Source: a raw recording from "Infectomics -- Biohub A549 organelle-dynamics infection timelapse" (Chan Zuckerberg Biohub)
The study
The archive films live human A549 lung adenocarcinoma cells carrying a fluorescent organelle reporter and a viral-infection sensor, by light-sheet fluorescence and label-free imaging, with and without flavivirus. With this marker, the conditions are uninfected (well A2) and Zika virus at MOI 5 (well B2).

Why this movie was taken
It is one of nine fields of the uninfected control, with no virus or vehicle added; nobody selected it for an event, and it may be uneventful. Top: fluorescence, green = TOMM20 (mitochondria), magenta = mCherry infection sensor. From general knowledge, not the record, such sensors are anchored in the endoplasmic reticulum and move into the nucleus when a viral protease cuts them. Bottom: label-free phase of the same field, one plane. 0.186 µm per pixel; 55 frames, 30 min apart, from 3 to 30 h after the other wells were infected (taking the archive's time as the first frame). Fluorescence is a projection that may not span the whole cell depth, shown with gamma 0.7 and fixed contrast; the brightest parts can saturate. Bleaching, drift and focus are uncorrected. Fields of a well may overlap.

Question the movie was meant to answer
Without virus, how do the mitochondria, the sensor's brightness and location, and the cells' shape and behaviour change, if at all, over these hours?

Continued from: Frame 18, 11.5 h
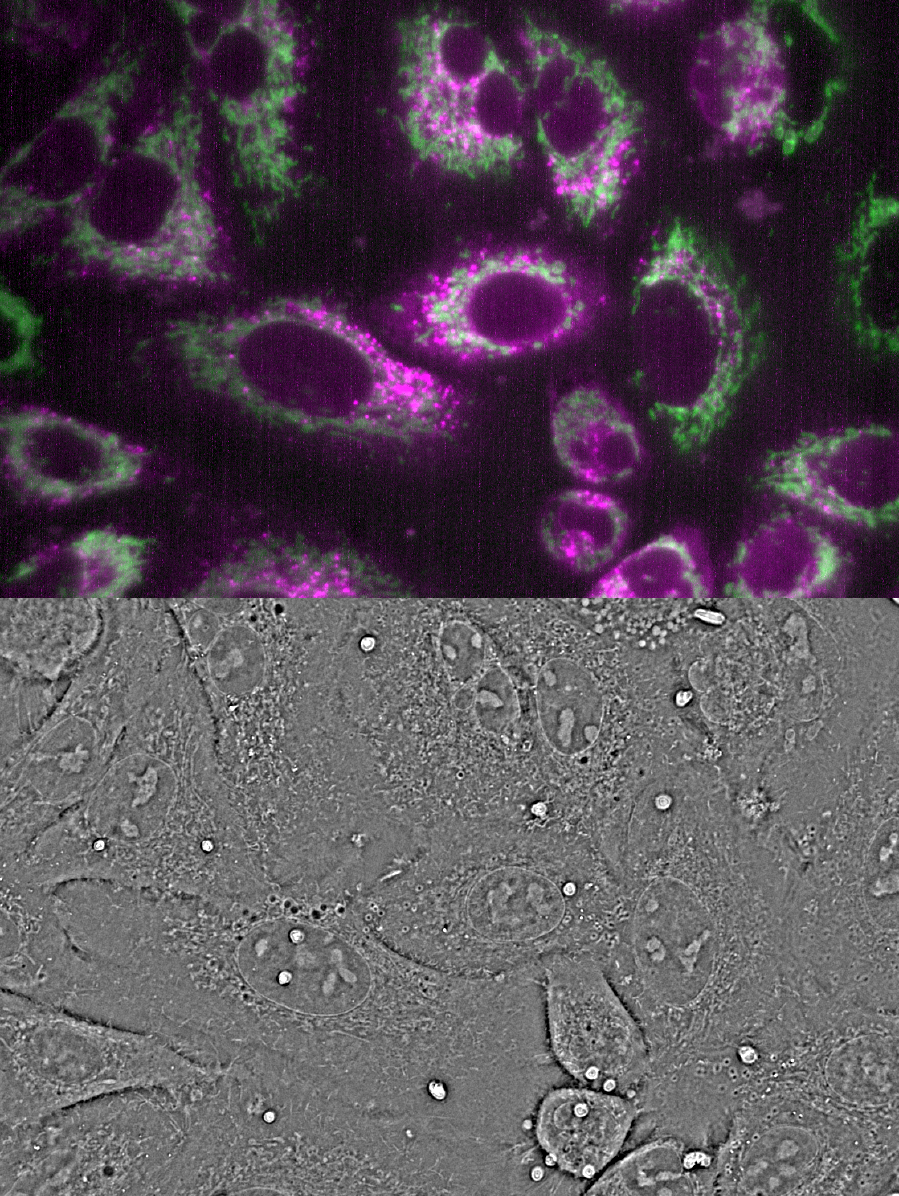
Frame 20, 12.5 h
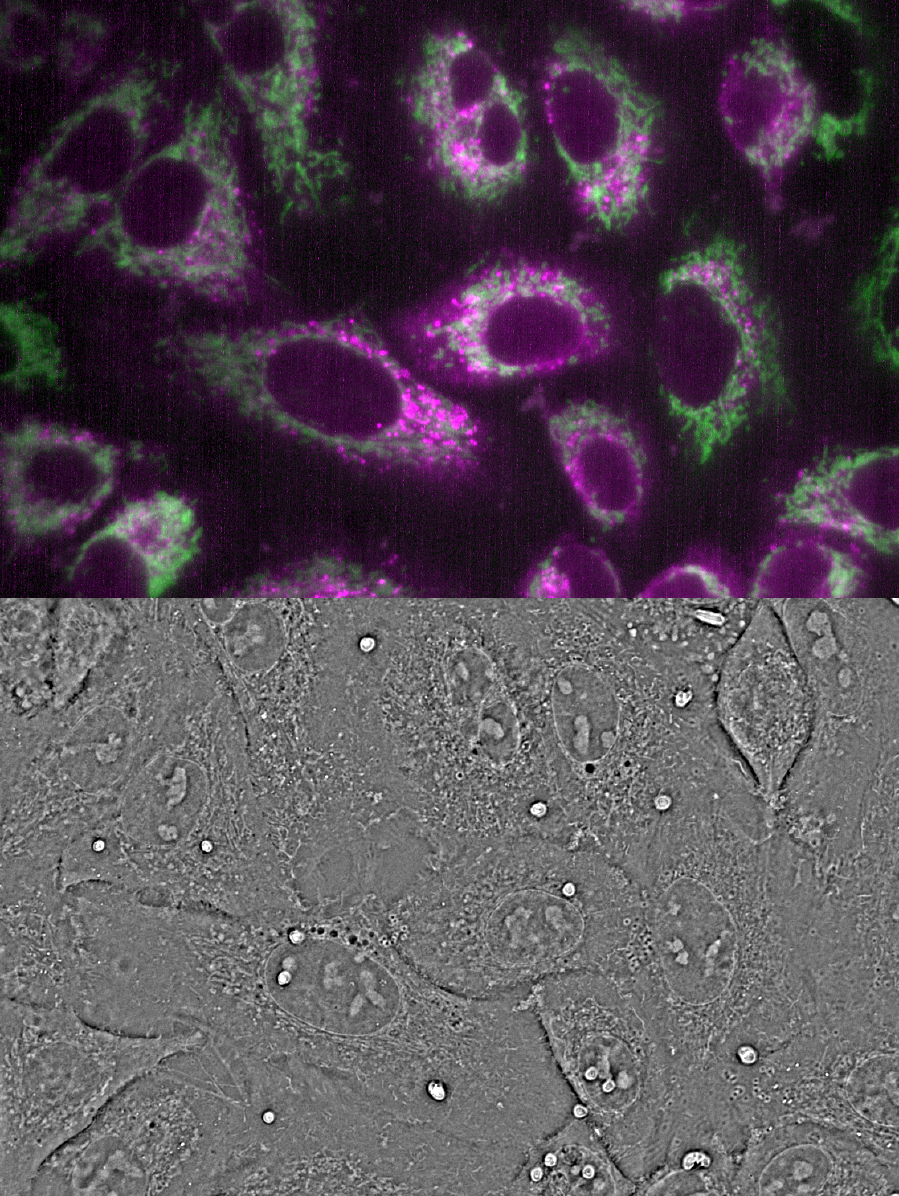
A third division completes at the upper-left edge. The dim cell that was round at 11.5 h is two rounded bodies by 12 h, and by 12.5 h two elongated daughters with beaded margins lie side by side, closing the last of the opening there. TOMM20 is faint in both, as in their mother.

The pair born at 11.5 h is re-entering interphase. The upper one flattens from 12 h, and phase now resolves nucleoli in its nucleus, a sign that ribosomal RNA synthesis has probably resumed. TOMM20 changes from a cap to a ring around that nucleus. Its sister moves away, partly out of view. Diffuse mCherry in the upper daughter's nucleus is about half its cytoplasmic level, against about a third in its mother at 10.5 h, so without virus a post-mitotic nucleus can look modestly sensor-positive.

At upper right, a flat cell draws in its margins from 12 h and is spindle-shaped by 12.5 h, leaving a tapered tail, as its mitochondria and mCherry compact. Contraction or early mitotic rounding would fit; I see no condensed chromosomes.

Much of the sheet shifts several micrometres away from the upper left while particles stay put, consistent with collective migration. Mitochondria in interphase cells stay threadlike.

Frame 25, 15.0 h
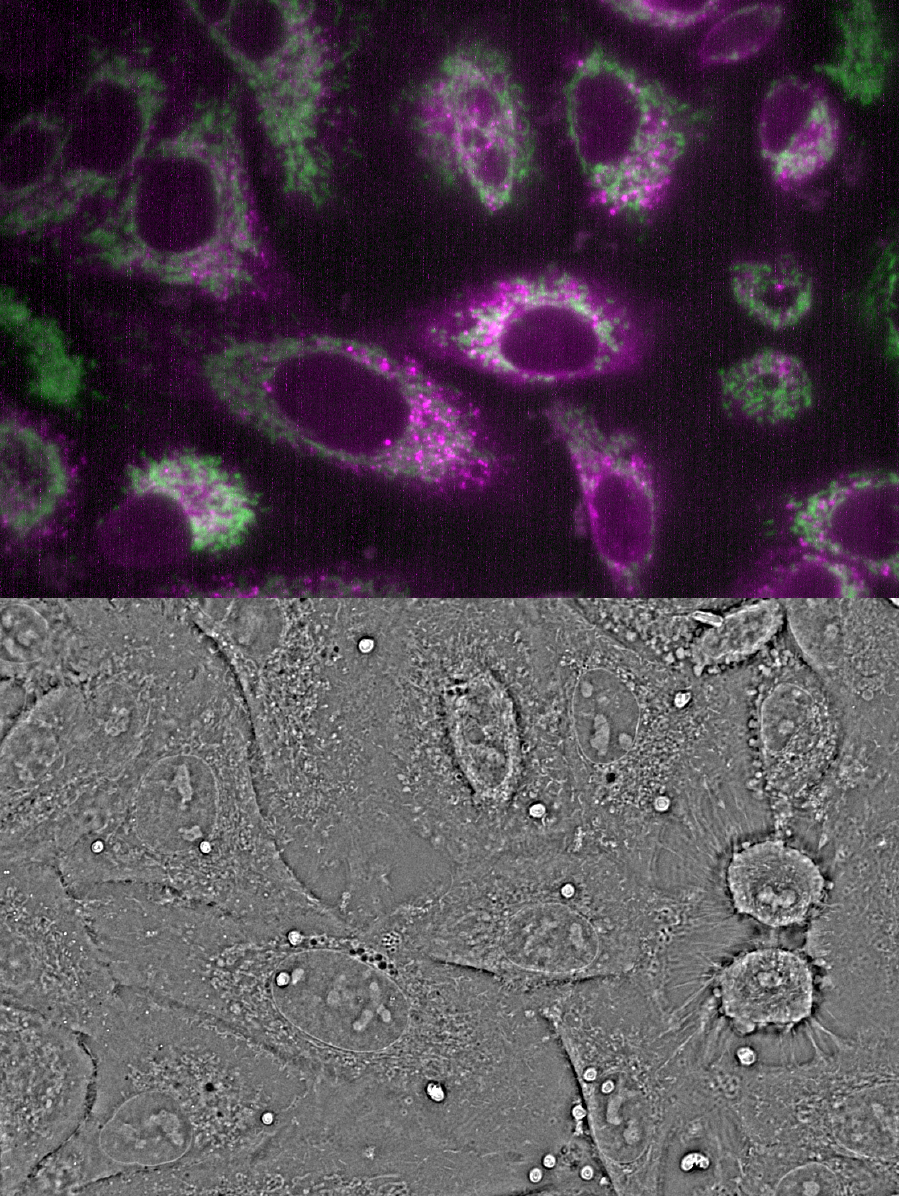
The uninfected culture divides twice more. The upper-right spindle-shaped cell rounds up by 13 h and is two cells by 13.5 h, so its earlier contraction was indeed mitotic entry. By 15 h the lower daughter has flattened, but its sister is still thick and elongated, and both keep beaded, probably blebbing margins. The lower one gathers mitochondria beside a nucleus with modest diffuse mCherry, about half its cytoplasmic level, another virus-free post-mitotic nuclear signal.

The strongly TOMM20-positive cell still has threads at 14 h. By 14.5 h it has drawn in its margins, and its mitochondria are short pieces scattered outside a central clearing, where phase shows irregular clumps, probably condensed chromosomes. Drp1-driven fission, promoted by Cdk1/cyclin B phosphorylation in mitosis in other cells (PMC7998912), would explain this fragmentation and help share mitochondria between daughters. By 15 h two rounded daughters, anchored by retraction fibres, each hold a ring of fragments; their diffuse mCherry remains weak, as in their mother.

The upper-centre cell tightens around its lobed nucleus by 15 h, which mitochondria and mCherry now overlie; contraction is likely, but mitosis is not evident. Interphase networks elsewhere stay threadlike.

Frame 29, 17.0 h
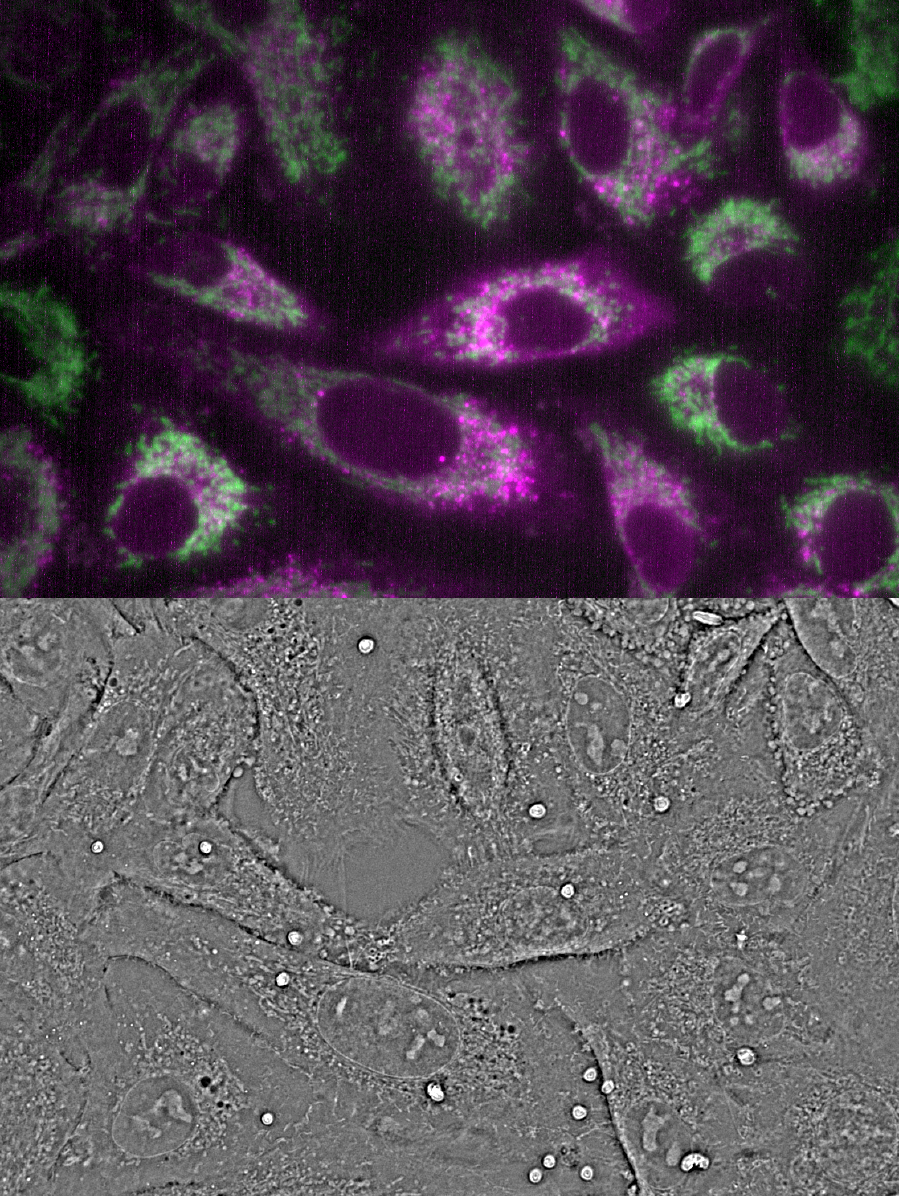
The pair that had just divided rapidly rebuilds interphase organisation. By 15.5 h both daughters have flattened, and their mitochondria form caps on the sides facing away from each other, leaving the new nuclei nearest the division plane. By 17 h the fragments have become denser, more threadlike networks, probably through mitofusin- and OPA1-driven fusion as mitotic fission signals fall. The lower daughter's cap swings to one flank by 16 h, and nucleoli are clear in both.

A sixth division occurs in the large, dim-TOMM20 cell at left. It rounds up by 16 h, is two cells by 16.5 h, and both daughters are elongated and flattening by 17 h, with mitochondria in each. Their nuclei show no strong mCherry. At the top edge, a cell cut off by the field is rounded with retraction fibres at 16 h and re-spreads with a beaded margin by 16.5 h, possibly another division.

The contracted upper-centre cell never rounds; its mitochondria loosen by 17 h, weakening mitotic entry. In the large cell below the centre, phase-dark vacuoles move from the nuclear flank toward the puncta-rich end, consistent with endolysosomal transport. No interphase nucleus clearly gains sensor.

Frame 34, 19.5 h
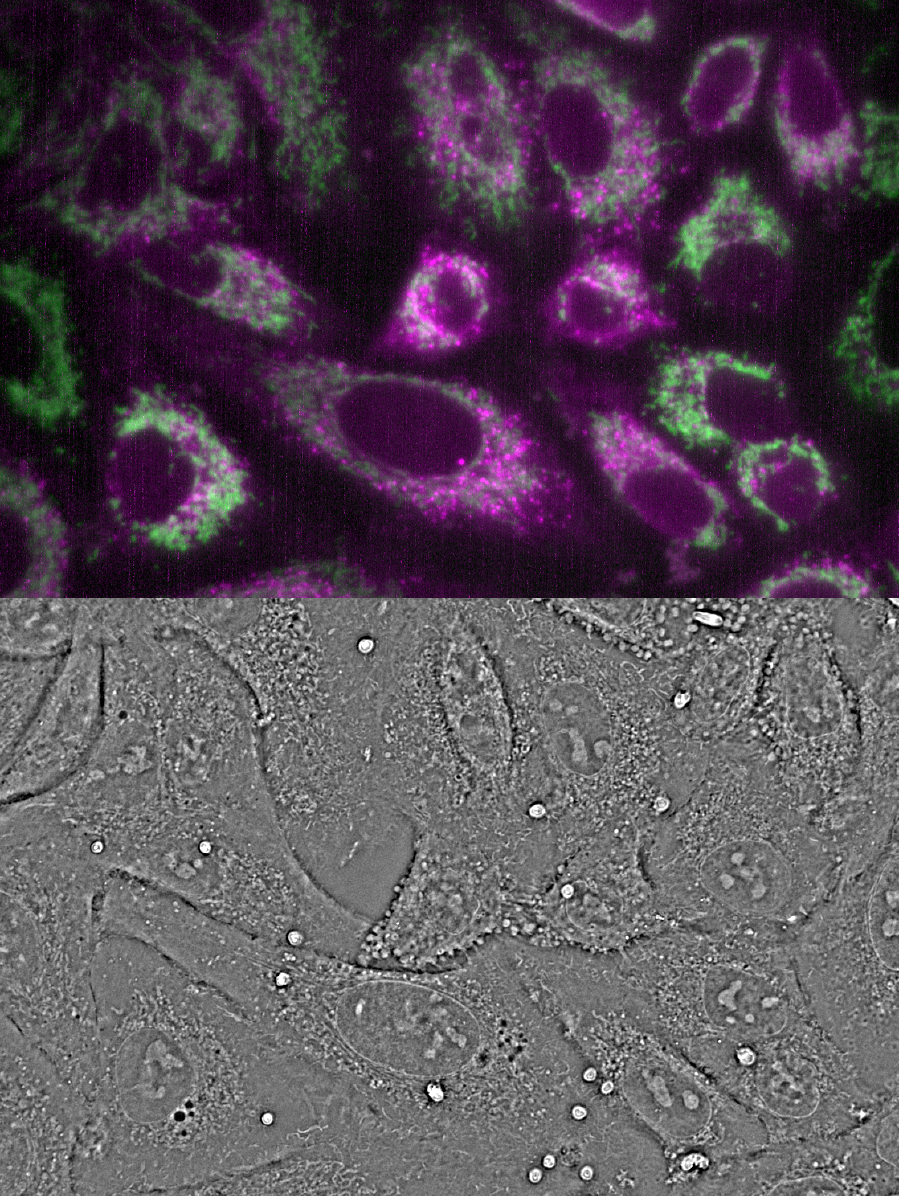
Two more uninfected cells divide, so proliferation continues well into imaging. The central cell goes fast: still spread with an intact nuclear outline at 17 h, it is round with radiating retraction fibres at 17.5 h and two round cells by 18 h. By 19.5 h both daughters are re-spreading, their beaded margins probably blebs. Mitochondria and abundant mCherry surround their reforming nuclei, which stay darker than the cytoplasm, consistent with sensor retention in ER and puncta.

The lower-right cell contracts by 17.5 h. One daughter appears by 18 h with scattered mitochondria and by 19.5 h has a ring of threads and nucleoli; its sister is probably at or beyond the edge. Modest diffuse mCherry in its nucleus again follows mitosis without virus.

The upper-centre cell's mitochondria spread outward and its nuclear lobes reappear, confirming reversible contraction. In the large cell below the centre, mCherry puncta disperse from one end along the nuclear flank, reversing the earlier clustering as mobile endolysosomes could. No interphase nucleus clearly brightens.

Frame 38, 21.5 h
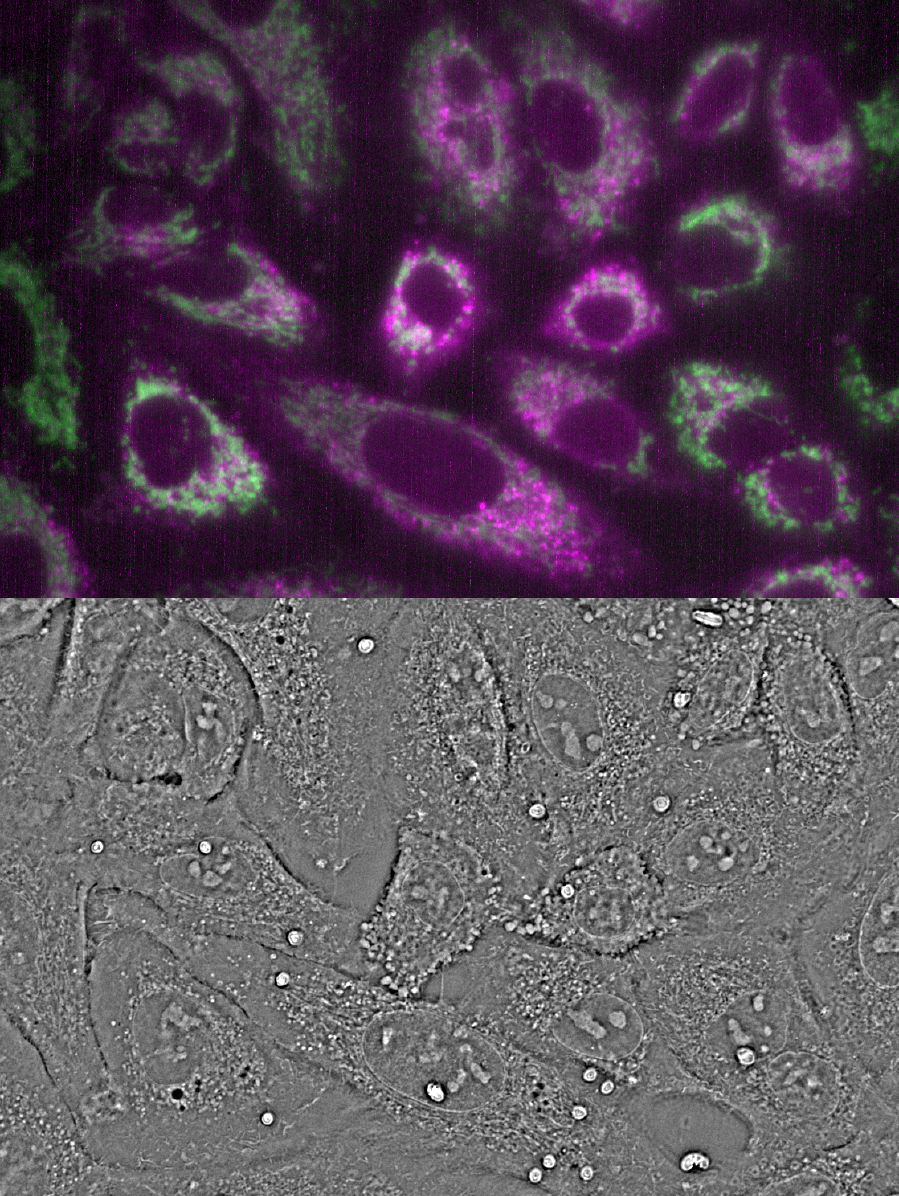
The uninfected culture divides again. A dim-TOMM20 cell at upper left, still spread at 20.5 h, rounds up by 21 h, when its nucleolus and nuclear outline are gone and mitochondria ring a clearing filled with coarse texture, probably condensed chromosomes. By 21.5 h two daughters lie there, each with mitochondria beside a small new nucleus. The upper one is pressed against an older neighbour with clear nucleoli, born at 16.5 h, and the two share one rounded outline, so these are separate cells and not one lobed nucleus.

Earlier daughters rebuild their interphase layout. In the central pair, the mitochondria and mCherry that overlay the nuclei clear by 21 h into perinuclear rings, thicker on one side. The nuclei stay darker than that cytoplasm, consistent with ER retention. Both cells remain compact with beaded, probably blebbing margins, so they re-spread more slowly than most daughters. In the upper daughter of the strongly TOMM20-positive cell, a dense cap thins into an arc reaching around the nucleus.

The mCherry-rich cell right of centre migrates toward the central pair, with most of its mitochondria ahead of the nucleus and a few threads trailing; a gap opens behind it by 20.5 h. Puncta in the large cell below the centre regroup at one end, again reversibly. No interphase nucleus clearly gains sensor.

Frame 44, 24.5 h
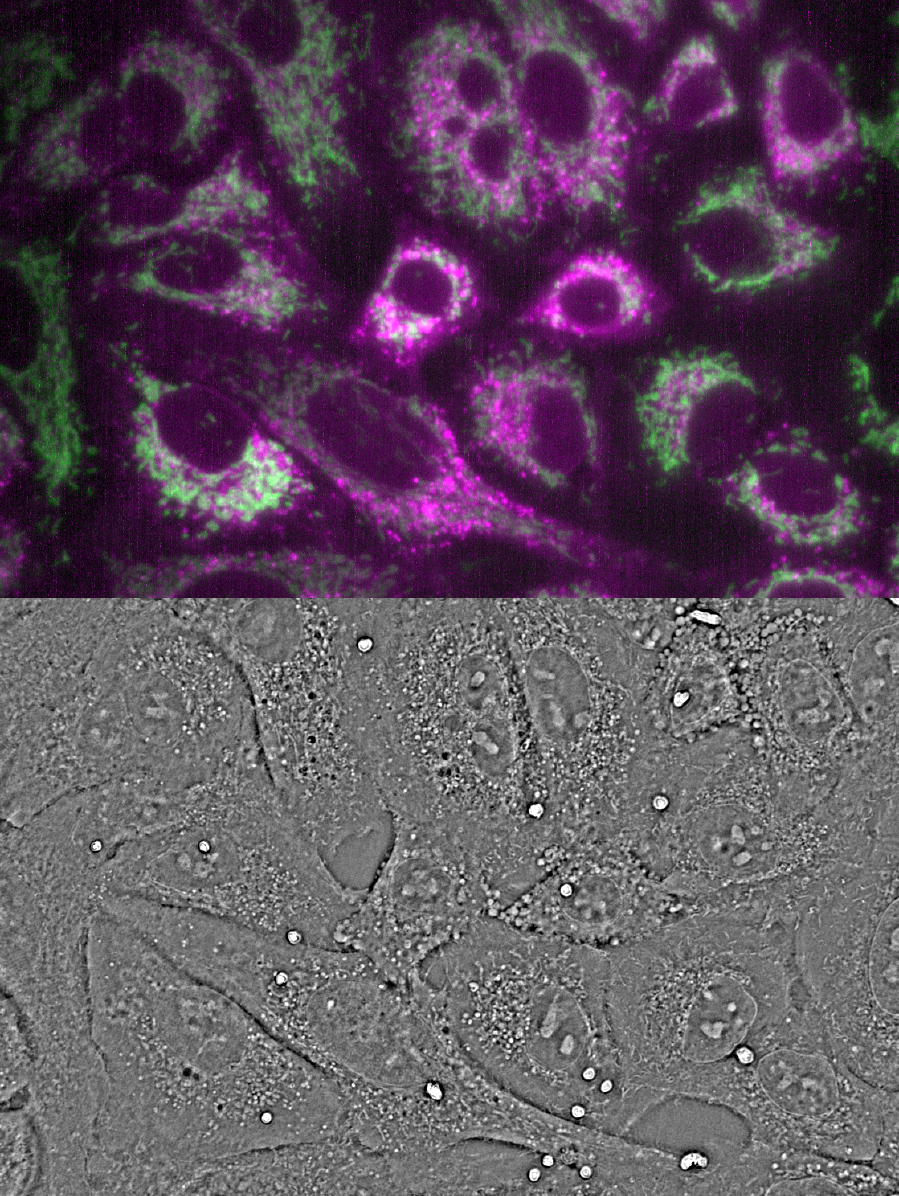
The large cell below the centre is migrating toward the upper left and probably adhering longer at its rear. Its nucleus moves that way by about 13 micrometres while the opposite end draws into a long tail by 24.5 h, with mCherry puncta along its lower-right flank and tail. TOMM20-positive threads increasingly cross its nucleus at 24 to 24.5 h; networks sharpen and both signals brighten across the field, so focus probably contributes.

The daughters born at 21.5 h at upper left re-spread within about an hour. By 22.5 h phase resolves nucleoli in both, the upper one's nucleus indented into two lobes, beside the rounder nucleus of the older neighbour. The upper-centre cell broadens, its mitochondria radiating around two nuclear lobes and a small third body, possibly a micronucleus. The left central daughter loses most of its beaded margin by about 22.5 to 23 h; its sister lags. The migrating cell right of centre rounds its outline, and mitochondria reach around its nucleus. One upper-right daughter compacts by 24.5 h, without evident mitosis.

At the far lower-left edge, a rounded cell at 23.5 h shows two adjoining outlines by 24 h, probably another division, though it is cut off. No interphase nucleus clearly gains sensor.

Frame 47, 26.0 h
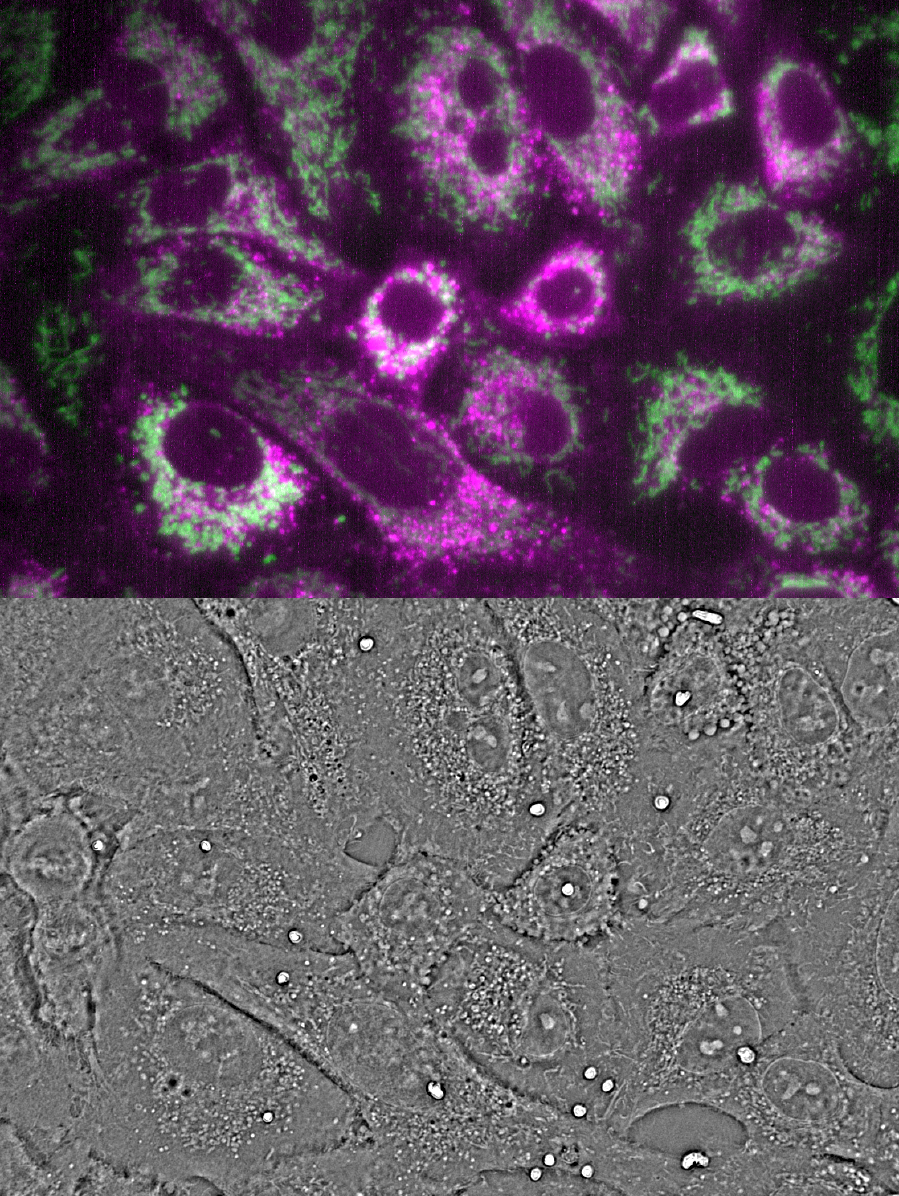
The large cell below the centre is releasing its rear. Its long tail thins by 25.5 h, and by 26 h the cell ends in a broad, blunt pole packed with mCherry puncta. The nucleus barely advances, so this is mainly retraction, which supports slow rear adhesion release. Actomyosin probably pulls the tail in, carrying the vesicles with it. TOMM20-positive threads still cross the nucleus.

At far left, a cell divides within half an hour. At 25.5 h it is flat, with one TOMM20 network around a large dark nuclear area; by 26 h two touching rounded bodies with beaded margins lie there, each holding a coarse bar or clump, probably separated chromosomes. Only sparse TOMM20 remains in view. Rounding can lift mitochondria out of the imaged depth, so this need not be loss. At the bottom edge, another cell scatters its mitochondria into short pieces by 25 h, shows thick rounded margins at 25.5 h and beaded ones at 26 h, so it is probably dividing too, though it is cut off.

The right central daughter withdraws its far tip and compacts, while the small gap near its sister narrows. The compact upper-right cell stays contracted without visible mitosis. No interphase nucleus clearly gains mCherry.

